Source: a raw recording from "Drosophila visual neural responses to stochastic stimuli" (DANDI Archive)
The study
The authors change ion channel expression in single cell types of the Drosophila motion-detection circuit and ask how the timing of excitatory and inhibitory inputs relates to the speed tuning of the direction-selective cells T4 (light edges) and T5 (dark edges). Tm3 is one of the excitatory inputs to T4.

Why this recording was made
It is one of many, across manipulated flies and genetic controls. This living female fly overexpresses the potassium channel slowpoke in Tm3 (T4T5_GC6f_Tm3_Slo). T4 and T5 in the optic lobe are imaged by two-photon microscopy (930 nm) with GCaMP6f, brighter as calcium rises. Left: fluorescence, fixed contrast. Right: dF/F against each pixel's 25th percentile in the clip, black -30.7% to white +188.1%, dim pixels damped. The clip is raw frames 1-780 of 12762, 4 averaged per frame (about 0.31 s), 0 to 59.69 s at the stated 13 Hz (a 3 Hz header is taken as an error). Frames appear already motion-corrected, so black margins and jumps may occur; 1 px smoothing, enlarged 2x. No bleaching correction. Scale, orientation, and what was shown and when are not recorded; stripes or uniform flicker are probably stray stimulus light. The clip was not chosen for its content.
Question for this recording: does fluorescence in the imaged field change over the minute, and if so where, when and how?

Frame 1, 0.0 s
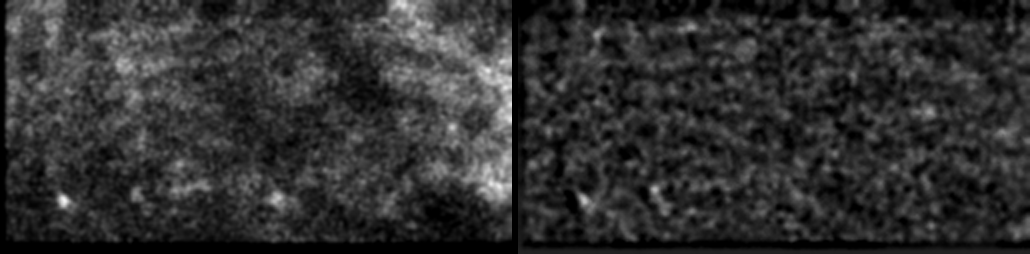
T4 and T5, the fly's first direction-selective neurons, carry the GCaMP6f here, so the signal reports their calcium. From other work, T4 dendrites in the medulla combine fast cholinergic excitation from Mi1 and Tm3 with differently timed, spatially offset inputs, including inhibition from Mi4, C3 and CT1. T5 does the equivalent for dark edges in the lobula, and both send axons to the four direction-tuned layers of the lobula plate. Slowpoke is a calcium-activated potassium channel. Extra channel in Tm3 should repolarize it sooner and probably shorten the excitation reaching T4, which could shift speed tuning. T5 does not rely on Tm3, but T4 and T5 signals cannot be separated here by label.

At the start, the neurites look close to their resting calcium level. The neuropil glows diffusely, strongest in a band along one edge and in a few compact spots, which may be boutons or neurite cross-sections. That pattern reflects indicator and process density as much as activity. The dF/F is fine speckle, mostly photon noise, with no coherent group of active terminals. Paired light and dark edges at one bright spot suggest slight tissue displacement rather than calcium entry.

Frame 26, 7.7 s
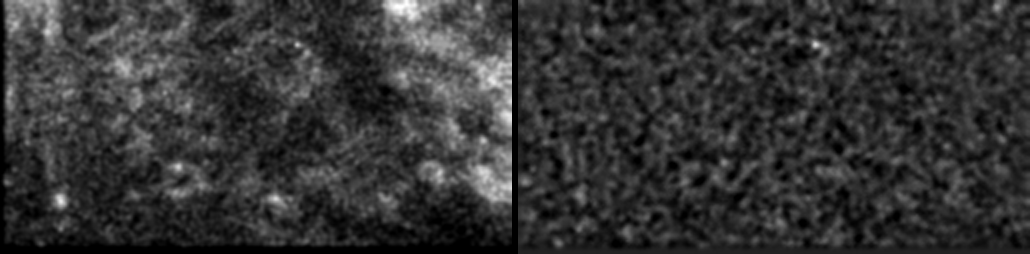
T4 and T5 stay near their resting calcium level through these eight seconds, with no group of terminals or dendrites rising together. The bright neuropil band and the compact spots keep their places and roughly their brightness, so this pattern mostly reflects where indicator-filled processes are densest. A slight lift within the band near 6.5 s is gone by 7.7 s and is no larger than the usual fluctuation. The single bright point now in the upper neuropil is too small and too isolated to count as a response; photon noise is as likely as a brief calcium rise in one fine process.

The paired edges seen at the start have disappeared while the spot itself remains, which supports tissue displacement. From other work, T4 and T5 respond weakly without motion in their preferred direction, so this quiet would fit a blank or ineffective stimulus. With the stimulus unknown and no control fly here, it cannot be attributed to slowpoke in Tm3.

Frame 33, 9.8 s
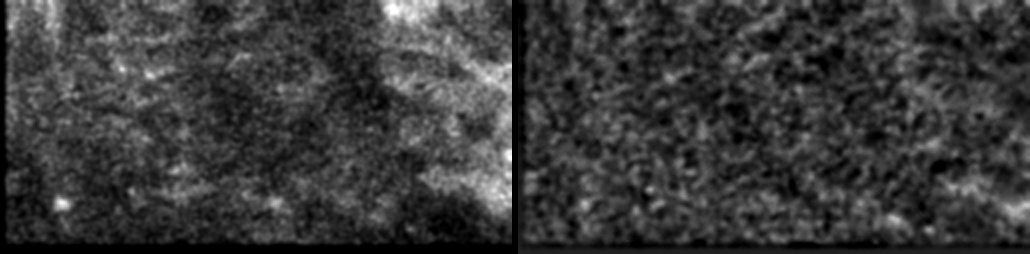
T4 and T5 show no convincing calcium response here; the main change looks like the brain moving within the imaging plane or through it. At 9.8 s the lower part of the bright neuropil band brightens along an oblique streak, but dark patches appear right beside it, and the rounded profiles there at 7.7 s have given way to elongated ones. Calcium entry should brighten processes in place, whereas this swap of shapes suggests that different neurites have come into view. The frame's margins also shift, as expected when motion correction follows a moving brain.

A weaker brightening in the same region at 8.0 s was gone by 8.3 s, within one averaged frame. GCaMP6f usually decays more slowly than that after a sizeable rise, so a brief displacement, perhaps from muscle or gut movement, is likelier. A small calcium rise hidden in the 9.8 s change cannot be excluded; persistence in the same processes once the tissue settles would support one.

The isolated point at 7.7 s vanished by the next frame, so it remains consistent with noise.

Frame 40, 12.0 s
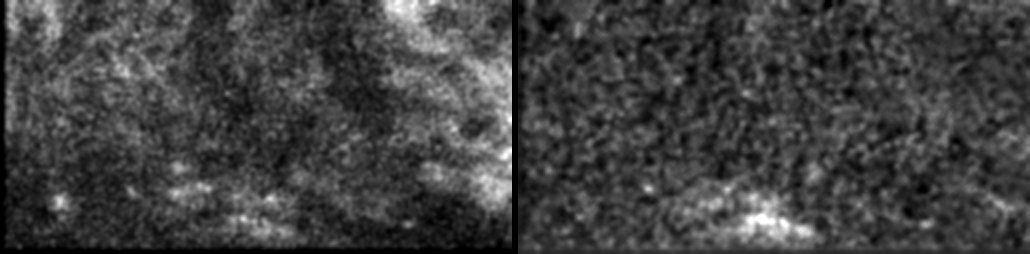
Some T4 or T5 processes at the lower edge of the field now show their first convincing calcium rise. They are near rest until 11.4 s, with at most a faint lift there. By 11.7 s a compact group is bright, and by 12.0 s the active patch reaches further from the edge, its centre shifted while the first site is still raised. The isolated corner spot and the bright band stay in register, and the brightened profiles match structures already faintly visible when the tissue was quiet, so movement through focus explains this poorly.

Because neighbouring visual columns project to neighbouring terminals (PMC5582866), such a spread could reflect motion crossing adjacent receptive fields. Other flies from this dataset, genetic controls included, begin a strong local rise within about a second of this moment, which points to a shared stimulus, though its content is not recorded. A small brightening of equal size in dim and bright tissue starts at the same time and is probably stray stimulus light. Nothing here isolates Tm3's slowpoke effect.

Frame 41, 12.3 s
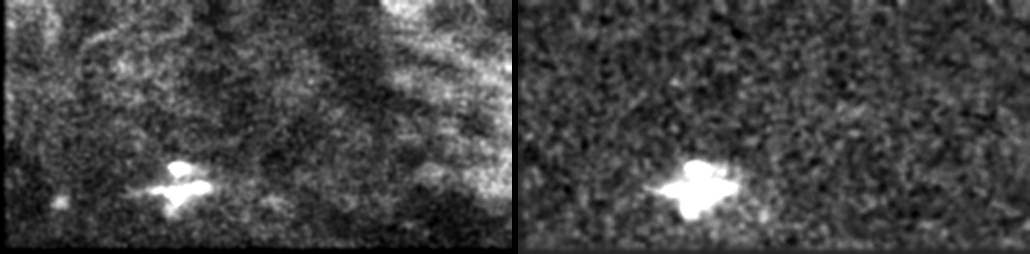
A compact cluster of T4 or T5 processes near the lower edge brightens abruptly within one averaged frame, beyond the dF/F ceiling and above everything else in the field. The same site was already about 50% above baseline at 12.0 s, so calcium is rising steeply in neurites already present, perhaps terminals serving one or a few neighbouring visual columns. The rounded part and the tapering part beside it may be separate branches, but which layer or cells they belong to is unknown.

The cluster lies next along the line from the lower edge, and the 12.0 s patch has not vanished: its inner part is still clearly raised while its outer part has fallen toward baseline. That is the trailing edge expected of GCaMP6f, whose fluorescence decays over about 200 ms (PMC6593119), less than one averaged frame. A thin curved process is faintly visible in the upper neuropil and the bright band looks somewhat streaked, but the surrounding tissue stays in register, so a shift of focus is an unlikely source of so large a change.

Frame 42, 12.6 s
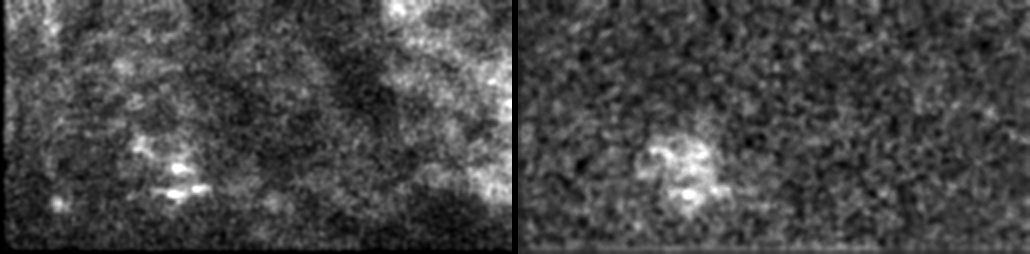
The active group of T4 or T5 processes stays large but moves on: the total raised area is almost unchanged from 12.3 s, while its centre has shifted further from the lower edge. The compact cluster has dropped from beyond the dF/F ceiling, yet its upper spot and the thin processes below remain bright at the same sites, as calcium clearing in place would leave them.

The elevated patch now includes an arched process and finer profiles that were dim at 12.3 s, with no comparable dark patch beside them. Calcium is therefore probably rising in neighbouring branches or columns as the first ones decay. Their shapes match processes that are faintly visible in the quiet tissue, which argues against a different neurite having moved into focus. A fall to about half within one averaged frame is compatible with GCaMP6f. Apart from the slight uniform brightening, the rest of the neuropil stays quiet, arguing against a field-wide neural response.

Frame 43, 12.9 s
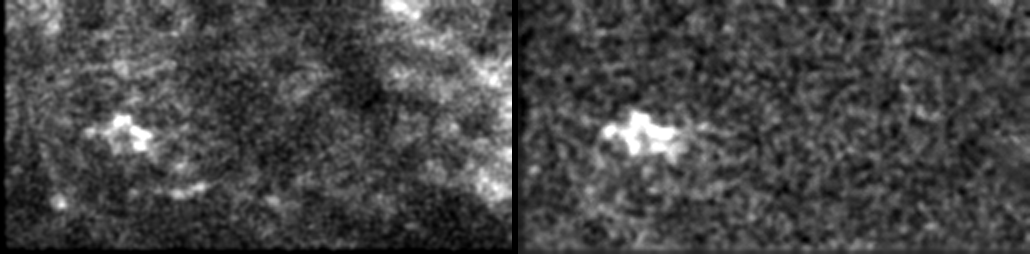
A local calcium rise is now travelling through neighbouring T4 or T5 processes rather than fading where it began. The lower processes, brightest at 12.3 to 12.6 s, have dropped toward baseline, although a thin one remains faintly visible in place. A branched cluster further from the lower edge has meanwhile risen past the dF/F ceiling. It partly overlaps the arched process that was only moderately raised at 12.6 s, so the earlier weak zone has become the new peak.

The compact corner spot and the bright neuropil band keep their places, so sideways brain movement cannot explain this shift. A neurite sliding through focus is also unlikely, because the new cluster coincides with processes already present in the quiet tissue.

Because T4 and T5 are retinotopic, the sequence would fit a small or moving stimulus crossing adjacent receptive fields, but the stimulus record is missing. Slowpoke's effect cannot be judged from it.

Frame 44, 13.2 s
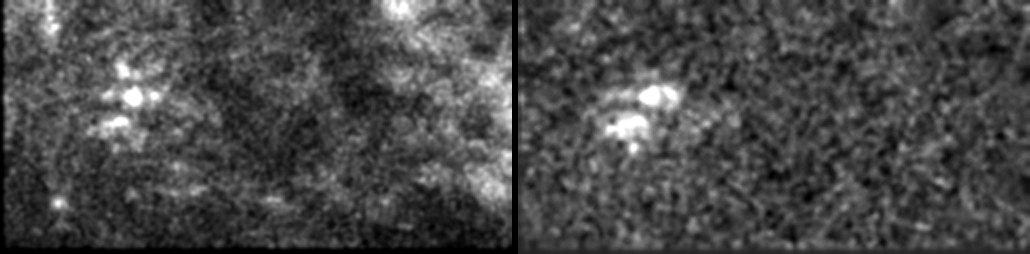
The calcium rise continues to advance through neighbouring T4 or T5 processes, now with two groups active at once. A new group, further from the lower edge, climbs from near baseline to well over 100% within one averaged frame. The part of the 12.9 s cluster nearest the bright neuropil band falls almost to baseline, while its opposite side stays raised, though reshaped. The lowest process has nearly faded.

Several steps in one direction, with the older site partly active as the next lights up, would fit successive columns being excited as a stimulus moves across their receptive fields. GCaMP6f decay would prolong the trailing signal by a frame or so. The isolated spot near the lower corner holds its place, so sideways drift is unlikely, and two separated groups, both matching structures visible at rest, argue against a single neurite sliding through focus. The rest of the neuropil shows no local response, so the drive is local; its cause is not recorded.

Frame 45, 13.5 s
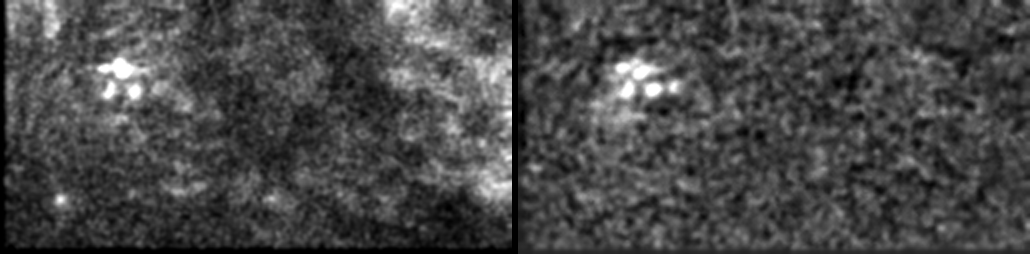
The calcium rise takes another step through neighbouring T4 or T5 processes, in the same direction away from the lower edge. The trailing group of 13.2 s has sunk to a faint haze at its old site, as expected if calcium is being cleared there. Two profiles further on now pass the dF/F ceiling; at least one was already visible at 13.2 s but barely raised, which favours calcium entry into a process already in focus.

The middle pair remains bright but sits slightly further along, and the isolated corner spot has shifted a little the same way. Some of this advance is therefore tissue displacement, though the new pair lies too far ahead to be explained by it alone. A weakly raised process beside the middle pair has also brightened strongly, so recruitment is spreading sideways too.

The five compact profiles could be boutons from several columns or branches of fewer axons. Sequential drive by a moving stimulus remains a guess; the rest of the neuropil stays quiet.

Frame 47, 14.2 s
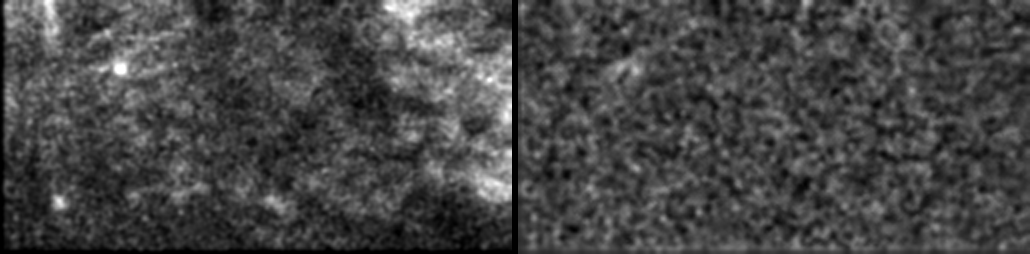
The local event in T4 or T5 ends here, and no further group of processes lights up ahead of it. By 13.8 s the middle pair and the profile beside it have fallen from around or above the dF/F ceiling to a weak residue. Only the two leading profiles remain strongly raised, now merged with a thin oblique process, and by 14.2 s they are a faint residue around a compact spot that stays bright in raw fluorescence.

This stepwise fading suits calcium being cleared after the drive stopped. Along the whole path most processes stayed above half their peak for only one or two averaged frames, about 0.3 to 0.6 s, which GCaMP6f can follow, since its decay takes about 200 ms (PMC6593119). The tissue stayed in register, and the bright profiles coincided with structures present at rest, so a bright neurite passing through focus is a poor rival. In about two seconds the activity had crossed from the lower edge to the upper neuropil in one direction. Slowpoke's effect still cannot be judged.

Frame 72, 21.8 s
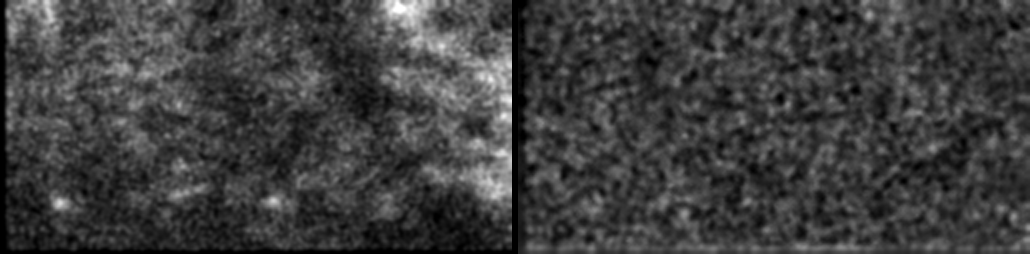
T4 and T5 return to near-resting calcium after the local event and stay there for the next seven seconds. By 15.4 s the faint residue has gone, and no process along the event's former path rises again. The dense neuropil band and the isolated corner spot persist, so the imaged region is the same. The compact spot that was brightest at the end of the event is dimmer but still recognisable at its site, as it was before the event, though it fluctuates with photon noise. It is therefore probably a resident bouton or neurite cross-section that brightened and then recovered in place, which supports calcium entry there.

What does not return at once is the uniform brightness. It stays up by about the same amount in dim and bright tissue until about 20 s and is only beginning to fall by 21.8 s. An additive change of this kind, outlasting the local signals, is probably stray light from a brighter display rather than calcium. The quiet says nothing specific about slowpoke in Tm3.

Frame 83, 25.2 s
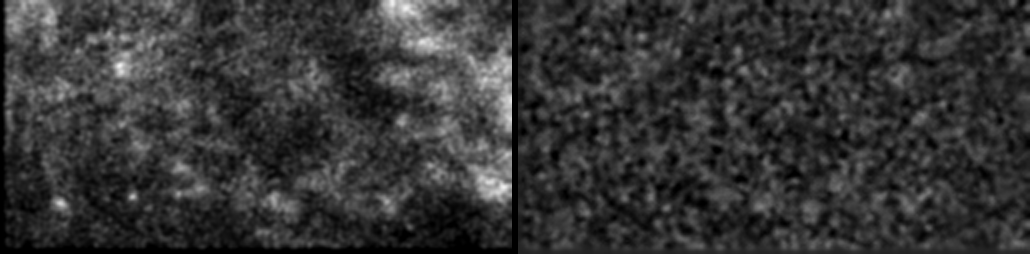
One thin T4 or T5 neurite probably carries a modest calcium signal here, in the neuropil on the side away from the bright band, while other processes stay near rest. A trace of it appears at 23.7 s, it stands out as a slightly curved line at 24.0 s, is strongest at 24.3 s, remains visible through 24.9 s and is lost in the noise by 25.2 s. Persistence in one place for about a second suits a calcium rise along a single axon or dendritic branch. The tissue stays in register at 24.0 to 24.9 s, so drift through focus is less likely, though it cannot be ruled out for one thin process.

Unlike the 12 to 14 s event, the signal stays well below the dF/F ceiling and recruits no successive neighbours. Yet several other flies of this dataset, including a Tm3-driver control, respond strongly at this time, so a shared stimulus probably reached this fly too. Meanwhile the uniform brightness falls back to its early level, as if the display were darkening. A dark edge driving T5 axons is possible but not shown.

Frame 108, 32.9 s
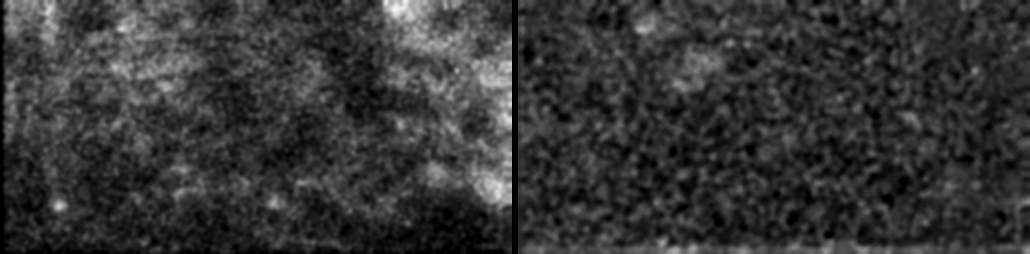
Some T4 or T5 processes are starting a local calcium rise at 32.9 s, in the upper neuropil on the side away from the bright band. A diffuse patch and a smaller spot beside it stand above the speckle, neither distinguishable at 32.6 s. The patch is hazy, broader than one neurite and without a dark partner, so it could be several fine branches or terminals of neighbouring columns rising together. The tissue is in register. The uniform brightness is only starting to rise again.

Earlier, a weak, slow sequence passes along the lower part of the field. A compact spot near the lower edge is raised from 25.5 to about 27.4 s, an oblique trail leading from it toward the bright band is raised from 25.5 to about 29 s, and the lower end of the band from 26.8 to about 31 s. All stay far below the dF/F ceiling. The order and the stable tissue suggest calcium in connected or neighbouring processes, perhaps driven while the display is dim, but the cause is not recorded. Otherwise the neurons stay near rest.

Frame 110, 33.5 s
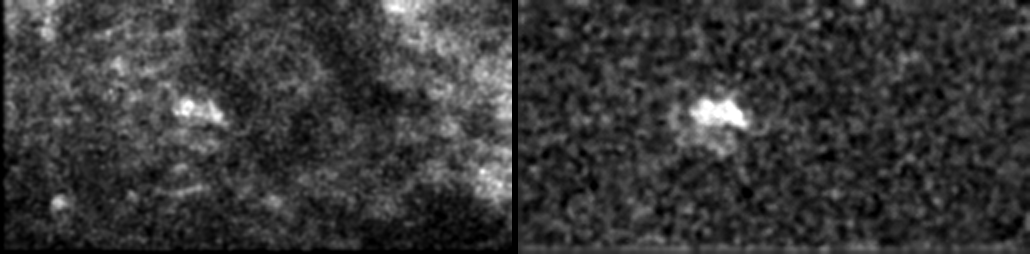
A strong local calcium signal now passes through T4 or T5 processes, the second such event. The small separate spot is lost by 33.2 s, when a beaded oblique process brightens beside the haze. By 33.5 s that process is no longer distinct, and a compact two-lobed cluster slightly nearer the lower edge exceeds the dF/F ceiling, with fainter haze below it. The original patch is near baseline, which fits GCaMP6f, since its decay is shorter than the interval.

Calcium is probably rising in successive neighbouring terminals or branches. The tissue stays in register, the corner spot holds its place, and the cluster matches structure already visible at rest, so a neurite sliding through focus is unlikely.

The advance runs roughly opposite to the 12 to 14 s event, but through different processes nearer the bright band. From other work, T4 and T5 terminals tuned to opposite directions occupy adjacent lobula plate layers (PMC5582866), so oppositely directed motion driving a neighbouring layer is a reasonable guess. Other flies, controls included, respond within about a second of this time. Slowpoke's effect remains unknown.

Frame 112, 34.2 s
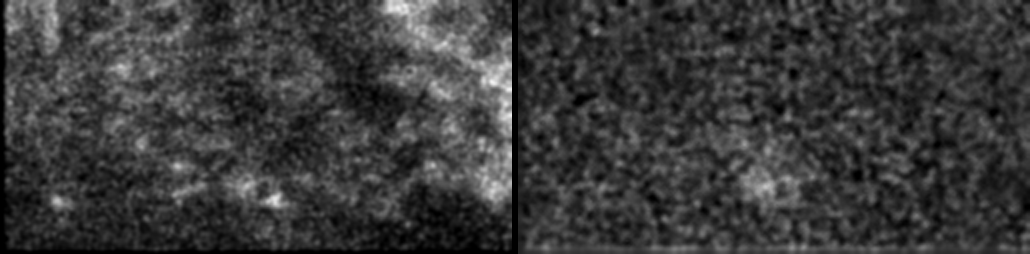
The calcium signal in T4 or T5 processes steps once more toward the lower edge and weakens. By 33.8 s the two-lobed cluster has fallen from beyond the dF/F ceiling to a hazy residue at its old site. Just beyond it, a compact process peaks where only haze lay at 33.5 s. By 34.2 s both are close to baseline, and a modest, diffuse rise lies further on, around two compact spots, one of them faintly visible beforehand.

That graded fading in place, with the next site already slightly raised before its peak, is what calcium passing through neighbouring branches or terminals should look like. Loss within about 0.6 s is compatible with GCaMP6f. The corner spot and the bright band stay in register, so displacement contributes little. The rest of the neuropil shows no local response, and only the slight uniform brightening, probably stray light, is growing again. Sequential visual drive is likely but the stimulus itself is not recorded.

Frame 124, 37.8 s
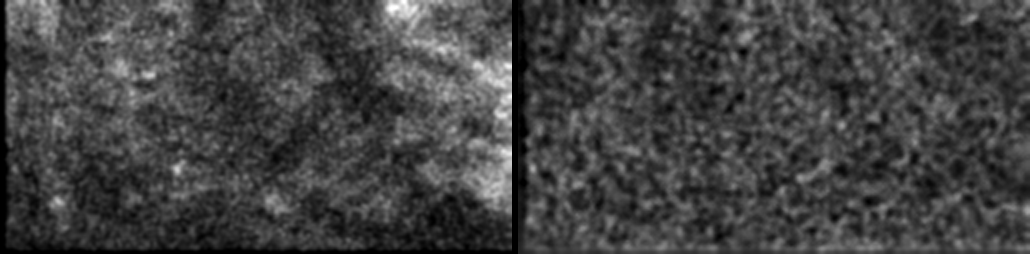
The second event reaches the lower edge before it ends. At 34.5 s a compact spot there becomes its last bright site, rising from about 36% to about 130% above baseline within one averaged frame. By 34.8 s it has fallen to under half of that, with a faint patch a little further on, and by 35.1 s it is back at baseline. No neighbouring process takes over.

The spot is a resident T4 or T5 profile, recognisable before and after, so it brightened and recovered in place. That strongly favours calcium entry over a bright structure passing through focus. The site lies near where the 12 to 14 s event began, as expected if this sequence ran the opposite way across the same stretch of neuropil.

From 35.1 to 37.8 s the local signals are gone and a short oblique line at 37.8 s is too slight to interpret. The uniform brightness keeps rising equally in dim and bright tissue, which probably reflects stray light from the display. The quiet says nothing about slowpoke in Tm3.

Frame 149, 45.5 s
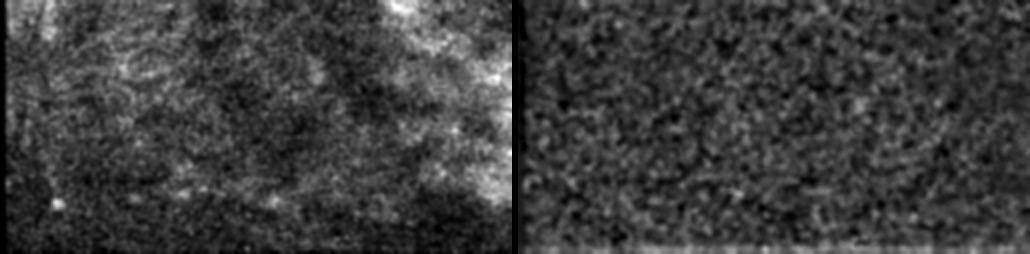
T4 and T5 stay close to resting calcium for these eight seconds, with no group of terminals or dendrites rising together and no third event like those at 12 to 14 s and 33 to 35 s. The dense neuropil band, the isolated corner spot and the compact profile near the lower edge that closed the second event all persist, so activity has been low in the same tissue, rather than the tissue having been lost from view.

The one disturbance, at 41.8 s, looks mechanical: the motion-correction margins shift, fine profiles blur and the corner spot is elongated, recovering by 42.1 s. No local signal accompanies it. Since tissue movement of this kind does not produce an apparent event, it supports reading the two earlier sequences as calcium.

The uniform brightness stays high until about 44.6 s and then begins to fall, much as it did after the first event. A steadily bright display without moving edges would be ineffective drive for T4 and T5, but this remains a guess.

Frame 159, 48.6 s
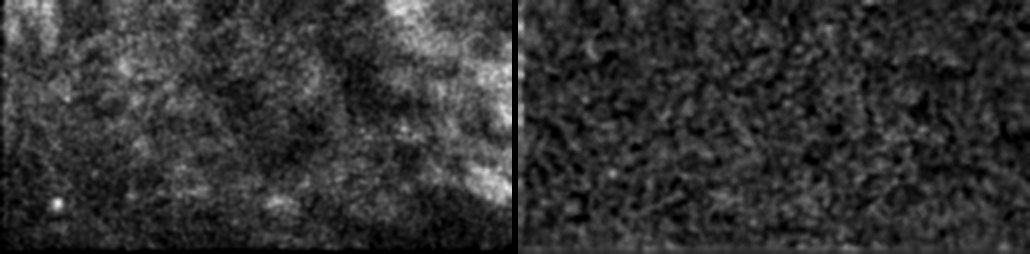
T4 and T5 in this plane remain near resting calcium for these three seconds, with no group of terminals or dendrites rising together and no sequence through neighbouring processes like the two earlier events. The dense neuropil band and isolated corner spot persist, so the same tissue is still being sampled.

The compact profile near the lower edge looks brighter at 48.0 s and broader at 48.6 s, but dF/F shows no clear rise there, so noise or slight defocus is likelier than calcium entry.

The uniform brightness falls steadily, probably as the display darkens. Four other flies of this dataset, two with slowpoke overexpressed in Tm3 and two controls, respond strongly at about 45 to 47.5 s, so this silence is probably not for want of a stimulus; the imaged terminals may simply not be tuned to it or not see it. A Mi1-driver control is silent here too, so the absence cannot be attributed to slowpoke in Tm3.

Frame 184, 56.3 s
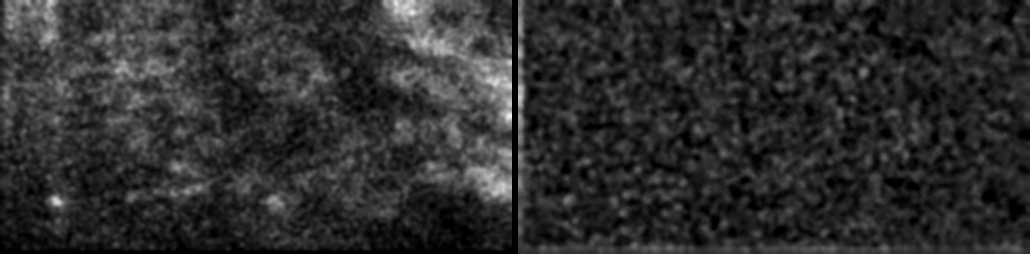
T4 or T5 processes along the lower field show a weak, slow local rise that interrupts the quiet, well below the dF/F ceiling. An oblique trail leading from the lower edge toward the dense band is raised at about 50.2 to 50.8 s. The lower end of the band is diffusely raised from about 50.2 s, and a short oblique process at its border is brightest from 51.7 to 52.9 s, in raw fluorescence too. Both drop by 53.2 s, only faint haze remains at 53.8 s, and by 56.3 s the area is near baseline.

The same trail and band end rose in the same order at about 25 to 31 s, again while the uniform brightness was low. That recurrence favours repeated drive of the same processes over chance. A slower time course than in the strong events means sustained or spread-out activity, since GCaMP6f itself decays in a fraction of a second. Brief displacements at 49.8 and 53.2 s and softer frames at 53.5 and 55.1 s leave some contribution from movement. No population response follows.

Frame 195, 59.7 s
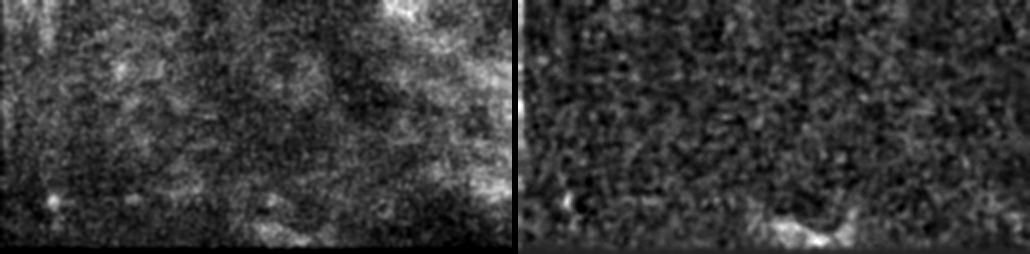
Some T4 or T5 processes at the lower edge begin a third strong local signal as the clip ends, after three more seconds near rest. Nothing stands out there at 59.1 or 59.4 s. By 59.7 s a broad patch with raised arms on both sides is bright in both raw fluorescence and dF/F, peaking at about 100% above baseline, while the neighbouring compact profile just above it stays in place and the rest of the neuropil stays quiet.

The patch lies where the first event began, and the uniform brightness has again been rising, so calcium is probably entering the same terminals or branches at the start of a repeat. The corner spot's paired edges show a slight displacement, but a larger one at 57.2 s produced no local signal. Other flies of this dataset, controls included, also begin a response within the last two averaged frames, which favours a shared stimulus. No later frame can test for decay or spread.

Over the minute, fluorescence changed in brief, travelling local episodes on a slow uniform brightness wave. Any effect of slowpoke in Tm3 remains undetermined.

